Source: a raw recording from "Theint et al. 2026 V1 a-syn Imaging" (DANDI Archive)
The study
Lewy body dementias involve alpha-synuclein aggregates in cortical neurons and impaired visual perception. Thy1-jRGECO1a mice were injected in primary visual cortex (V1) with alpha-synuclein pre-formed fibrils, which seed aggregates, or a control solution, then imaged awake through a cranial window over the following months.

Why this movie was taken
It is one of many recordings of spontaneous or grating-evoked activity, made to compare neuronal activity between treatments. Mouse 122, head-fixed before a black screen, 8 months after injection, V1, 50 µm deep; the file does not say fibrils or control. No stimulus is given. Left: jRGECO1a fluorescence (calcium indicator, brighter when neurons and their processes fire; it does not report aggregates). Right: same field, dF/F over each pixel's 30th percentile in this clip, black 0% to white +60%; faint flickering grain is photon noise. The clip is 59.6 s, 150 frames, 0.4 s apart, each averaging 4 raw frames (10 Hz), an excerpt of a 3000-frame recording. Pixels 1.1 µm. Averaging and smoothing hide fast or tiny events; frames are rigidly aligned but motion in depth remains, and bleaching is uncorrected. The clip was not chosen for its content and may be uneventful.

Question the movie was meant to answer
What spontaneous calcium activity, if any, occurs in this field, where and when?

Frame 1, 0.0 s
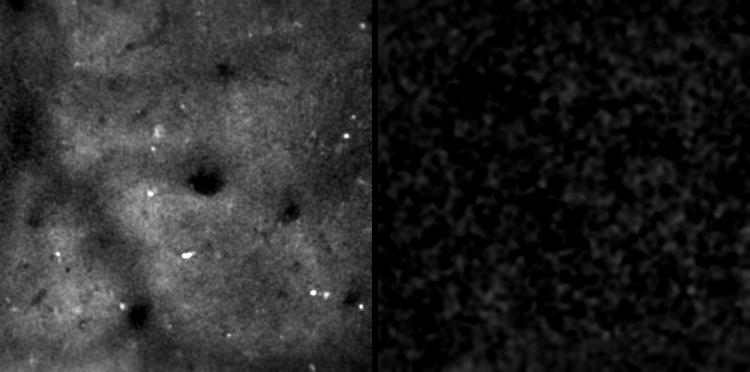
At 50 µm below the surface of V1, this field should lie in layer 1, where somata are sparse and the tissue is mostly neuropil: apical tuft dendrites of pyramidal neurons from deeper layers, meshed with local, long-range cortical and thalamic axons. Thy1 drives jRGECO1a mainly in pyramidal neurons, so the diffuse fluorescence is probably their fine, unresolved processes. When an axon fires, or a dendrite receives strong input or a back-propagating spike, calcium enters through voltage-gated channels and NMDA receptors, binds the indicator and brightens it; pumps and buffers then restore the baseline over hundreds of milliseconds. The round dark holes are probably vessels cut in cross-section, and the broad dark band along one side is probably the shadow of a surface vessel. The compact bright puncta may be indicator accumulated in lysosomes, which jRGECO1a is known to do, or lipofuscin; their brightness alone does not mean firing, nor does it mark alpha-synuclein.

The recording asks what these processes do in an awake mouse without a stimulus, where activity can reflect ongoing network and arousal state. Right now the neuropil is near its baseline: dF/F shows only faint grain, with no dendrite, cell or patch standing out, including in the close-up. Silence of individual thin processes cannot be inferred.

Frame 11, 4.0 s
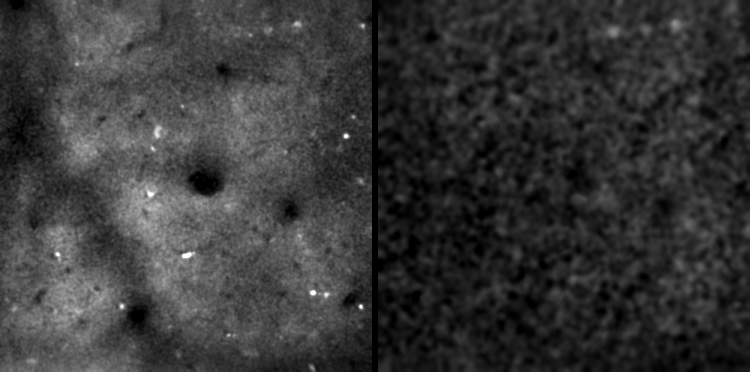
The layer 1 neuropil fluctuates weakly and together. Diffuse fluorescence is about 7% above reference at 0.4 s, dips, reaches 8% at 1.2 s, most in the half above the central vessel, and is gone by 2.0 s; after a faint, partial return and another low at 3.2 s it is up about 8% again at 4.0 s, across most of the tissue. Many axons and tuft dendrites sharing brief, loosely synchronous input could do this. In V1 neurons of Thy1-jRGECO1a mice the signal halves in 110-180 ms [PMC6181368], so falls within one frame are within the indicator's reach. Brain movement in depth could also do it, so population activity is probable, not established.

At 2.4 s a ring roughly 10 µm across, beyond the large vessel shadow, brightens by about a quarter for one frame. Its dark centre suggests a small cell with cytosolic indicator around its nucleus, but one frame is too brief to prove firing. At 4.0 s a short row of small discs and puncta near one edge stands out above the diffuse rise, as small cells or processes sharing that input might. The brightest isolated puncta stay steady in dF/F, which fits stored indicator or lipofuscin.

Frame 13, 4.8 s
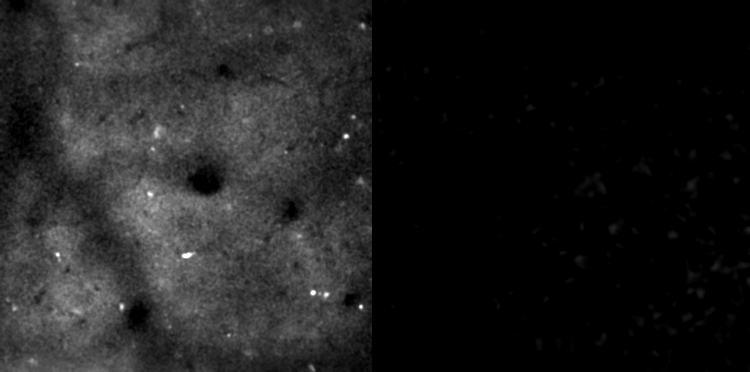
The whole layer 1 field dims together, as if shared input to its axons and tufts had paused. The neuropil is still about 5% above reference at 4.4 s and about 6% below it at 4.8 s, with every quarter of the field involved. The row of small discs and puncta near the edge fades with it.

Dropping beneath the reference needs no movement: the reference is each pixel's 30th percentile in a minute of fluctuating signal, so the tissue spends part of its time below it whenever input flags. Nor is the speed a problem, since jRGECO1a clears within a few hundred milliseconds in these mice. The steady bright puncta act as an internal control, because stored indicator or lipofuscin ignores calcium but would dim or broaden if the brain left the focal plane. Together they keep their brightness and width through this drop, while the neuropil loses a tenth of its signal.

A bright spot beside the central vessel shrinks and some thin dark lines look sharper, so a slight shift may be added. A pause in shared activity is the likelier main cause, though no electrical recording confirms it.

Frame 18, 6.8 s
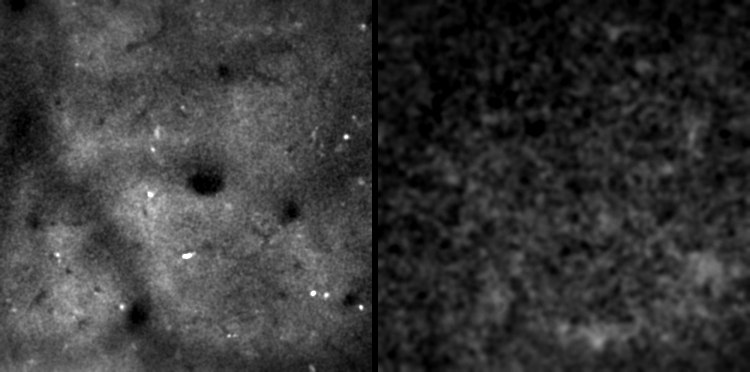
The layer 1 neuropil recovers from its lull in two steps, unevenly enough that local calcium entry is a good candidate. It is about 8% below reference at 6.0 s, slightly above at 6.4 s and about 8% above at 6.8 s. The half below the central vessel leads, opposite to the first rise, which was strongest above it, so the shared input probably does not always start in the same place.

A soft patch beyond the smaller vessel, roughly 25-30 µm across, stands about 10% above its surroundings at both 6.4 and 6.8 s, and a second patch along the margin stands out at 6.8 s. Both are broader than one dendrite and could be clusters of tuft branches or axons sharing input. Their persistence or extent argues against grain.

A thin streak also appears near a steady punctum at 6.8 s, faintly. The steady puncta keep their combined brightness, so a depth shift explains the rise poorly, though a small tilt cannot be excluded. A wave travelling across the field is not established, because the rise occupies only two frames.

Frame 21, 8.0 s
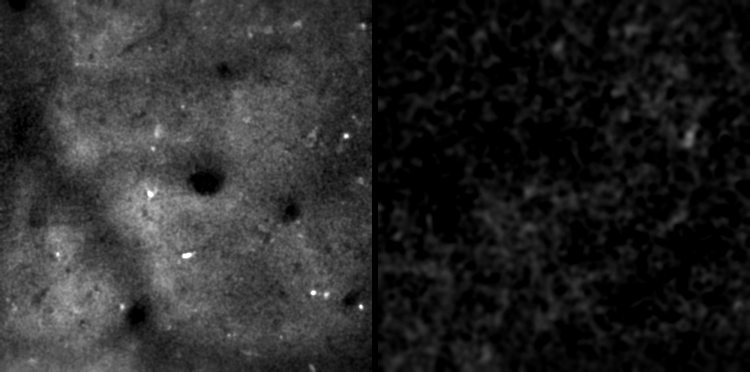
The diffuse rise in the layer 1 neuropil peaks and then fades over about 0.8 s, as expected if shared input to axons and tufts tails off. It is highest at 7.2 s, about 10% above reference and up to 15% below the central vessel and across the large vessel shadow, halves by 7.6 s, and is within 2% of reference at 8.0 s. The soft patches of the previous rise are gone by 7.2 s, so the input has shifted within the field or their local share has ended.

Some compact signals are better read as movement or refocusing. At 7.2 s a bright spot sits directly against a dark one at the vessel near that shadow, and at 7.2 and 7.6 s a brighter patch hugs the rim of a smaller vessel. Where plasma excludes the indicator, a slight wall shift can produce large dF/F without firing.

At 8.0 s a small structure near a steady bright punctum brightens by about a quarter. In the raw field it is a ring around a dark centre with a short process, which looks like a small cell body with indicator excluded from its nucleus. A brief burst is plausible, but one frame does not prove it.

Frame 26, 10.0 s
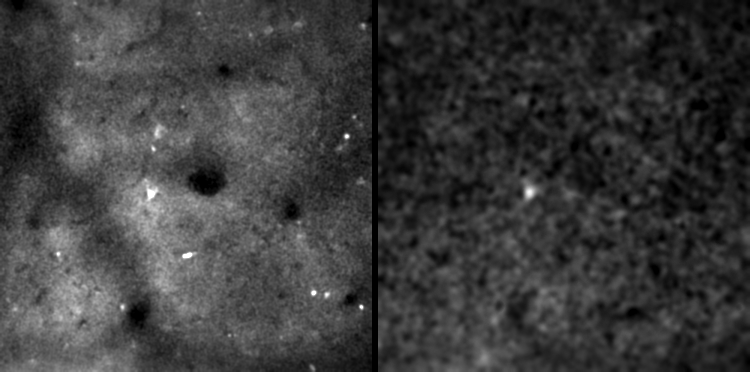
A compact body near the central vessel gives the strongest local signal so far, and sustained calcium entry into a small cell is the best reading. It is faintly raised at 8.4 and 8.8 s, jumps by 9.2 s to roughly half above its reference, and holds there through 10.0 s while the surrounding layer 1 neuropil climbs from about 4% to 10% above its own. In Thy1-jRGECO1a mice the signal halves in 110-180 ms [PMC6181368], so a plateau this long needs repeated firing or prolonged input.

The body is a wedge with short prongs around a very bright core. The outer wedge and its prongs light up together, which is why it seems to grow: cytosol that was dim becomes visible. A small neuron with proximal dendrites and a core of lysosome-stored indicator would look like this; the core alone says nothing about firing. A perivascular macrophage is less likely, since Thy1 drives the indicator in neurons and the body lies some tens of micrometres from the vessel's wall.

More of the body entering focus remains possible, but most other bright puncta stay steady. A second, weaker spot at 9.2 s is gone by 9.6 s, too brief to interpret.

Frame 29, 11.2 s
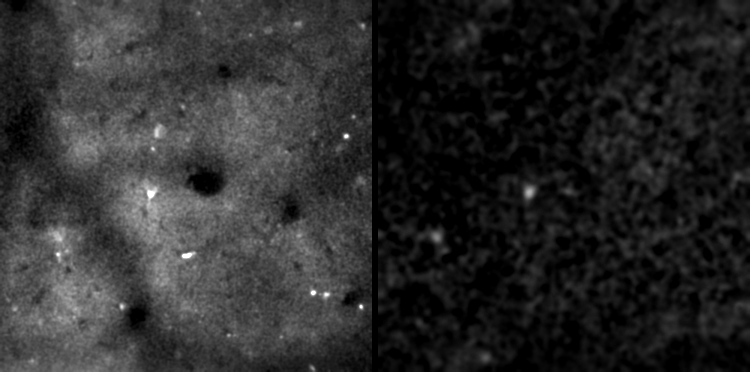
The layer 1 neuropil reaches a new high and subsides, while two compact structures follow separate courses. At 10.4 s the diffuse signal is about 12% above reference, strongest in the half below the central vessel; it halves by 10.8 s and is only about 3% above by 11.2 s. Shared input to tufts and axons that builds and then wanes over a second would do this, and the indicator is fast enough to follow it. The steady puncta do not change with it.

The wedge near the central vessel stays high through 10.4 s, then dims without disappearing, its prongs fading around the steady core. Its roughly 2 s elevation outlasts the neuropil peak, so it is not simply following it. Repeated firing that slackens explains this well; a changing focal depth is possible but less needed.

Across the vessel shadow, a hazy patch just above a steady punctum appears at 10.8 s, about a fifth above its surroundings, and is stronger at 11.2 s. The punctum itself holds its size, which favours local calcium entry over refocusing. The patch has no clear outline, so it could be a slightly out-of-focus small cell or a knot of processes.

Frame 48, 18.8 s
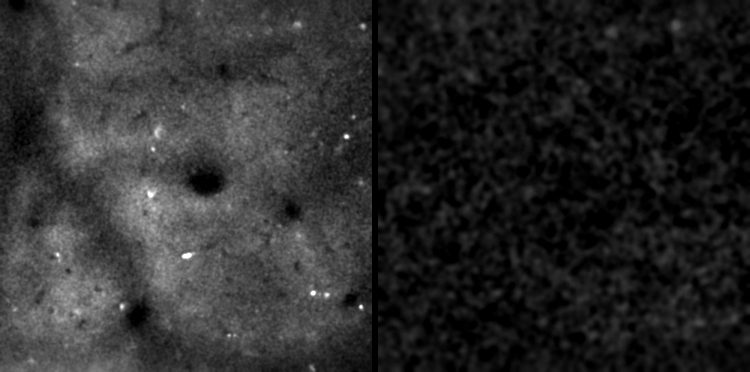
The layer 1 neuropil goes through its slowest decline so far and a quick recovery, most simply a lull of a second or two in shared input. Diffuse signal is about 6% above reference at 12.4 s, patchy at 13.6 s, below reference almost everywhere from 14.8 s and about 12% below at 16.0 s. It is still 10% below at 16.4 s, then returns within one frame, at 16.8 s, and stays a few per cent above reference to 18.8 s, with one dip at 17.6 s.

Bright and dark parts of the tissue lose the same proportion, whereas the steady puncta keep their brightness and width. That argues against defocus, against less light reaching the tissue, and against a dilating surface vessel absorbing more of it, since each would dim the puncta too.

The wedge near the central vessel shrinks to its bright core through the trough and regrows afterwards, as a small neuron would if it shares the lull and its cytosol darkens. The hazy patch across the vessel shadow peaks at 11.6 s and is almost gone by 12.4 s, having lasted about 1.6 s; it lifts weakly again at 14.0-14.4 s. A row structure near the edge is faintly raised at 12.4 and 18.8 s.

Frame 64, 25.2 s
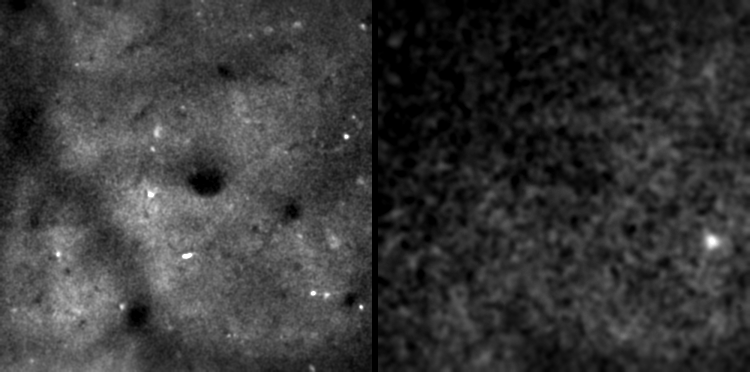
Two small cell-like bodies give the best evidence yet of local firing, at different times. Beside a steady bright punctum, a ring around a dark centre with a short process lifts by roughly a third at 20.0 s, then again from 23.6 s, peaking about half above its surroundings at 24.0 s and fading through 24.4 s. The ring, about 12 µm wide, fits a small soma whose nucleus excludes the indicator, with the start of a dendrite, though a process wrapped around an unlabelled cell or capillary could look similar. Calcium from a short burst of spikes would give this rise and fade.

Near the smaller vessel, a second body about 15 µm across, with no bright punctum there before, is absent at 24.8 s and strong at 25.2 s. It too could be a soma that began to fire.

The neuropil falls to about 8% below reference at 22.0 s, for one frame, and builds from 23.6 s to 9% above at 25.2 s, most around and below the new body, as shared input might produce. The steady puncta do not follow either change, so refocusing explains these events poorly. The wedge near the central vessel dims and recovers modestly over the same period.

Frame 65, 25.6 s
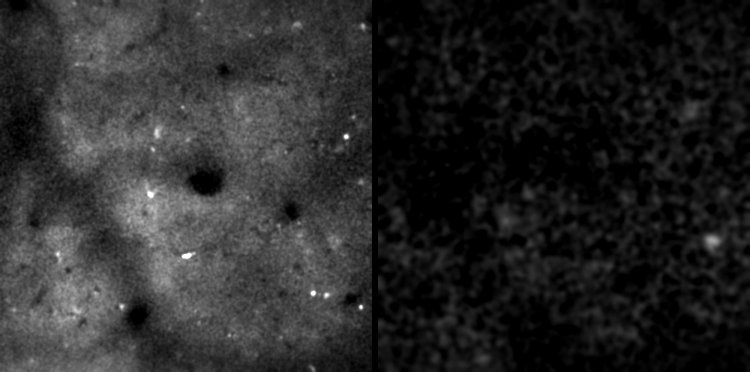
The compact body near the smaller vessel is dimming but still raised, as expected if calcium is being cleared after a burst of firing. It falls from about 40% to roughly 30% above its surroundings within 0.4 s and stays in place. In V1 somata of Thy1-jRGECO1a mice the signal halves in 110-180 ms [PMC6181368], so a single burst ending at 25.2 s should have left less; a few later spikes or prolonged input probably held it up.

The layer 1 neuropil around it falls more steeply, from about 9% to 2% above reference, and only a fifth of the field is below. The body therefore outlasts the shared rise instead of merely riding on it, which strengthens the case for local activity. Shared input that ends sooner than one cell's spiking would give this pattern.

Fine dark lines look sharper and a bright body below the central vessel seems to gain a short tail, so a slight shift is possible. But the steady puncta keep their brightness through the step, which leaves movement a weak explanation for either fall.

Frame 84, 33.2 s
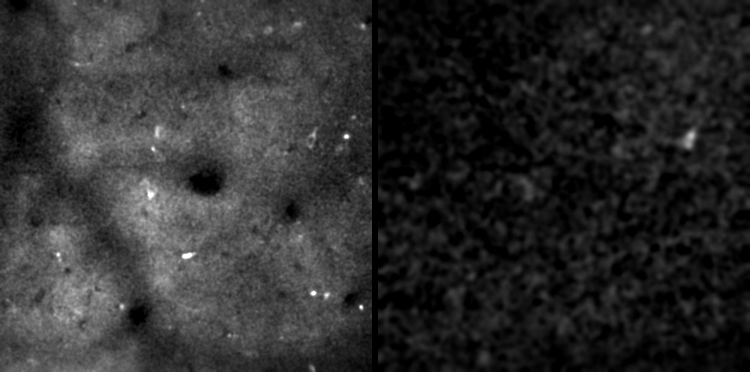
The layer 1 neuropil passes through an abrupt lull, after which the ring-shaped cell beside the steady punctum fires again, the clearest local event here. The neuropil is at reference at 28.0 s, about 14% below it in every part of the field at 28.4 s, and back by 29.2 s. It then stays within a few per cent of reference and recovers evenly to about 4% above by 32.0 s. A synchronous pause in axonal and tuft input could be this brief, and the indicator is fast enough to show it; the steady puncta lose only a few per cent, within their usual scatter.

The ring lifts weakly at 28.0 s, is dark in the lull, lifts by about a quarter at 28.8 and 29.2 s while most neuropil is still low, stays dark through 32.0 s, then jumps to about 40% above its surroundings at 33.2 s. That independence from the neuropil favours spikes in one cell over a shared change of focus.

The body near the smaller vessel has lost its signal by 26.0 s, as calcium clearance predicts. The wedge near the central vessel stays small through this period and faintly regains prongs from 32.0 s, as a weakly active cell would.

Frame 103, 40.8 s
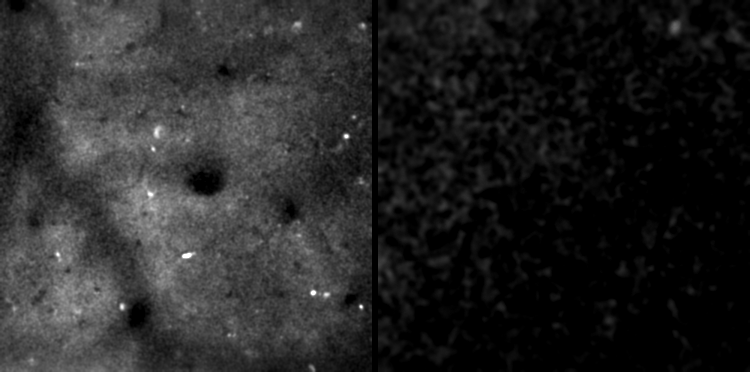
The ring-shaped cell falls silent while the wedge near the central vessel becomes the active one. The ring fades over about 0.8 s after 33.2 s, from 40% to 25% and then 13% above its surroundings, and is dark by 34.4 s, as a burst followed by calcium clearance would be.

The wedge lifts from 37.2 s, stands about 30% above its surroundings from 37.6 to 38.4 s, dips, and lifts again at 39.6 s with its upper prong showing, before shrinking to its core by 40.8 s. A second or more at this level needs repeated calcium entry. It begins as the neuropil rises but stays high at 38.4 s, when the neuropil has sunk back, so the cell follows shared input only in part.

The layer 1 neuropil dips about 4% below reference at 36.0 s, rises about 8% by 37.6 s, most in the half above the central vessel, rises again at 39.2 s, and returns to reference by 40.8 s, lower on the side away from the large vessel shadow. At 37.6 s a soft patch beyond the smaller vessel stands out where one stood at 6.4 and 6.8 s, so the same group of processes may be recruited again. An edge body brightens at 40.8 s, too briefly to interpret.

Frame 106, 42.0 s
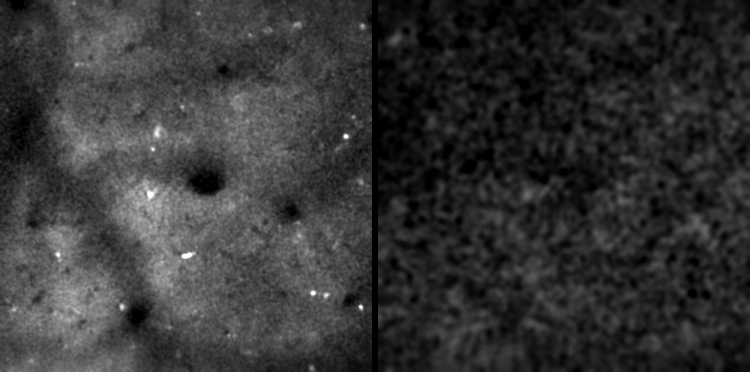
The layer 1 neuropil rebounds within a frame or two, as if shared input to its axons and tufts had resumed. Diffuse signal is slightly below reference at 41.2 s, about 6% above at 41.6 s and 7% above at 42.0 s. It is strongest below the central vessel and toward the smaller vessel, the part that had dimmed most, and weakest near the opposite corner, where signal had lingered. The wedge near the central vessel regains some size over the same frames as the edge body fades, so the two are not driven by one simple signal.

A pair of steady puncta shows as dark dots within the brightened neuropil at 42.0 s. Stored indicator or lipofuscin ignores calcium, so its share of the light does not grow with the rest; taken over many such puncta, brightness and width hold nearly constant through the rebound. That favours a calcium rise over the brain returning to focus, although small tilts could still shape which side leads.

A faint patch beyond the smaller vessel appears only at 42.0 s, too weak and brief to call activity.

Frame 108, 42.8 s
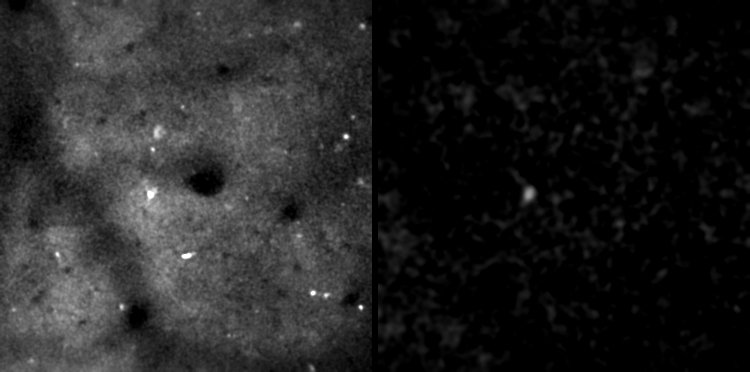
The layer 1 neuropil dims again while the wedge near the central vessel brightens, so this body has activity of its own. Diffuse signal falls from 7% to about 2% above reference by 42.4 s and lies about 1% below by 42.8 s, with weak remnants nearer the large vessel shadow. The wedge jumps to around a third above its surroundings at 42.4 s and stays there at 42.8 s.

Repeated calcium entry into a small cell explains this best: the outer body and its prongs brighten around a core that is bright all along, as cytosol would around stored indicator. Its opposite course to the neuropil shows that it does not simply mirror the shared signal. By 42.8 s it looks rounder, and a bright body above the central vessel rounds up too, so a slightly different optical section may contribute to its shape. Such a shift would have to spare the other steady puncta, which keep their brightness to within their usual scatter.

No other process shows a convincing transient.

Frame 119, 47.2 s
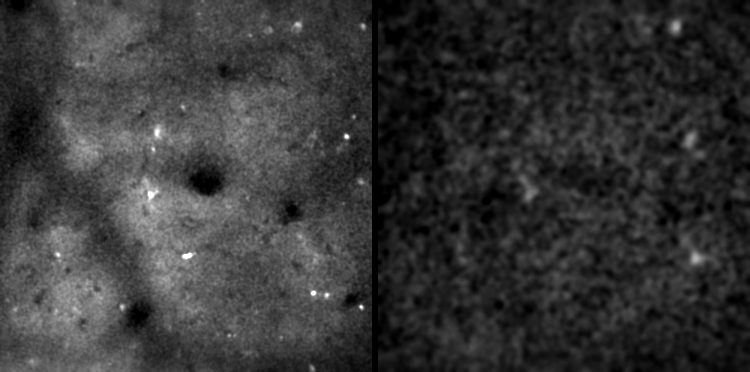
Two compact cell-like bodies brighten separately while the layer 1 neuropil stays near its reference. The ring-shaped cell beside the steady punctum lifts from 44.4 s to about 40% above its surroundings at 44.8 s, fades at 45.2 s and is dark at 45.6 and 46.4 s. It jumps again to about half above at 46.8 s, one frame before the neuropil recovers, and is still a third above at 47.2 s. Rapid rises followed by slower fades are what bursts of spikes in one small neuron would give.

Across the vessel shadow another body is strong at 45.6 s, fades at 46.0 s, is nearly gone by 46.4 s and lifts weakly at 46.8 s. In the raw field it is an arc around a dark spot roughly 10 µm across, so it too may be a small soma, cut off-centre. Nearby puncta do not change, which makes refocusing of these two a weaker explanation.

The neuropil rises unevenly by 43.6 s, hovers at reference at 46.4 s, and rises about 8% field-wide at 47.2 s. The wedge regrows its upper prong with that rise, as if it shared the input. A spot below the smaller vessel appears only then, so its activity is uncertain.

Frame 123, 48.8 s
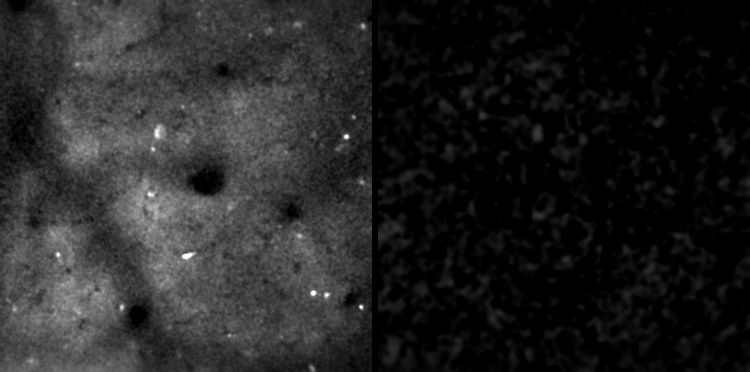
The ring-shaped cell beside the steady punctum stays raised while its surroundings fade, which points to repeated firing in one small neuron. It holds roughly 30-40% above its surroundings from 47.6 through 48.4 s, with a second lift at 48.4 s; since the signal halves in 110-180 ms in these mice [PMC6181368], one burst could not last that long. The layer 1 neuropil meanwhile slides from about 6% above reference at 47.6 s to 3-5% at 48.0 and 48.4 s.

By 48.8 s the ring has fallen to about a third of its last value and the neuropil has slipped just below reference, with about half the field on either side of it. A 0.4 s step spans two to four half-decays of the indicator, so clearance after the last spikes accounts for the ring's fall, and shared input may simply have eased at the same moment. The steady puncta stay bright, which makes a depth shift the weaker explanation.

The spot below the smaller vessel fades over about 0.8 s, compatible with clearance after a brief burst. The wedge near the central vessel loses its prong and shrinks to its core as the shared signal wanes.

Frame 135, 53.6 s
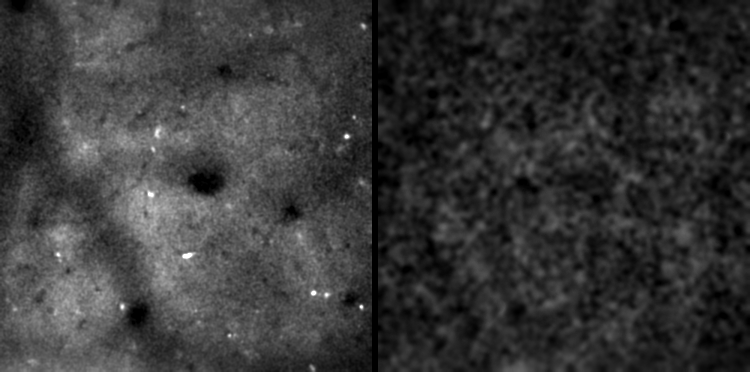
The layer 1 neuropil goes through the deepest loss of signal so far and then rebounds, which reads best as a pause of about a second in shared input. Diffuse signal is slightly below reference at 49.6 s, about 6% above by 50.8 s, more in the half above the central vessel, and sinks to 9% below at 52.0 s. It reaches about 18% below at 52.4 s in every part of the field, is 16% below at 52.8 s, and is back about 9% above at 53.6 s.

The steady puncta are the key control: through this trough their brightness and width stay within a few per cent of normal. Defocus, weaker excitation or absorption by a filling vessel would have dimmed them as well. Calcium in many axons and tufts falling together fits better, and in V1 neuropil, activity is known to be coherent over at least 200 µm [PMC5519560]. What made the input pause, perhaps a change in arousal, is not recorded.

At 50.8 s a soft patch beyond the smaller vessel stands out, where similar patches appeared earlier. The wedge brightens modestly with the 51.2 s rise, narrows, and does not regrow at 53.6 s, so it does not share every rebound. The ring-shaped cell stays dark.

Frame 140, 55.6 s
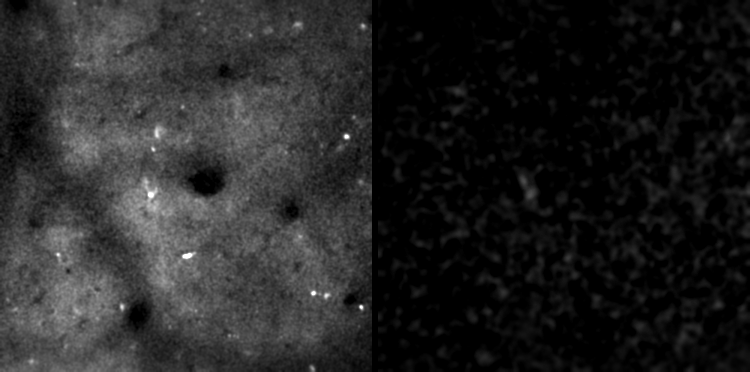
The layer 1 neuropil holds its rise at 54.0 s, about 8% above reference, eases to 4% by 54.8 s, returns to 8% at 55.2 s, then falls to its reference by 55.6 s. Shared input that comes and goes within a second would do this, and the fast indicator allows the last step; the steady puncta do not change with it.

The wedge near the central vessel regrows its upper prong from 54.4 s, peaks at 55.2 s about a quarter above its surroundings, and remains raised at 55.6 s, prong included, after the neuropil has faded. Calcium entering its body and prong together, with a little activity outlasting the shared input, would explain this. A shift bringing more of it into focus is possible but not needed.

Across the vessel shadow, the arc-shaped body that lit at 45.6 s lights again at 54.0 s, about a fifth above its surroundings, holds through 54.8 s and fades at 55.2 s. It stays clear while nearby neuropil dims. Returning in the same place, around the same dark centre, it fits one small neuron firing again, more weakly than before.

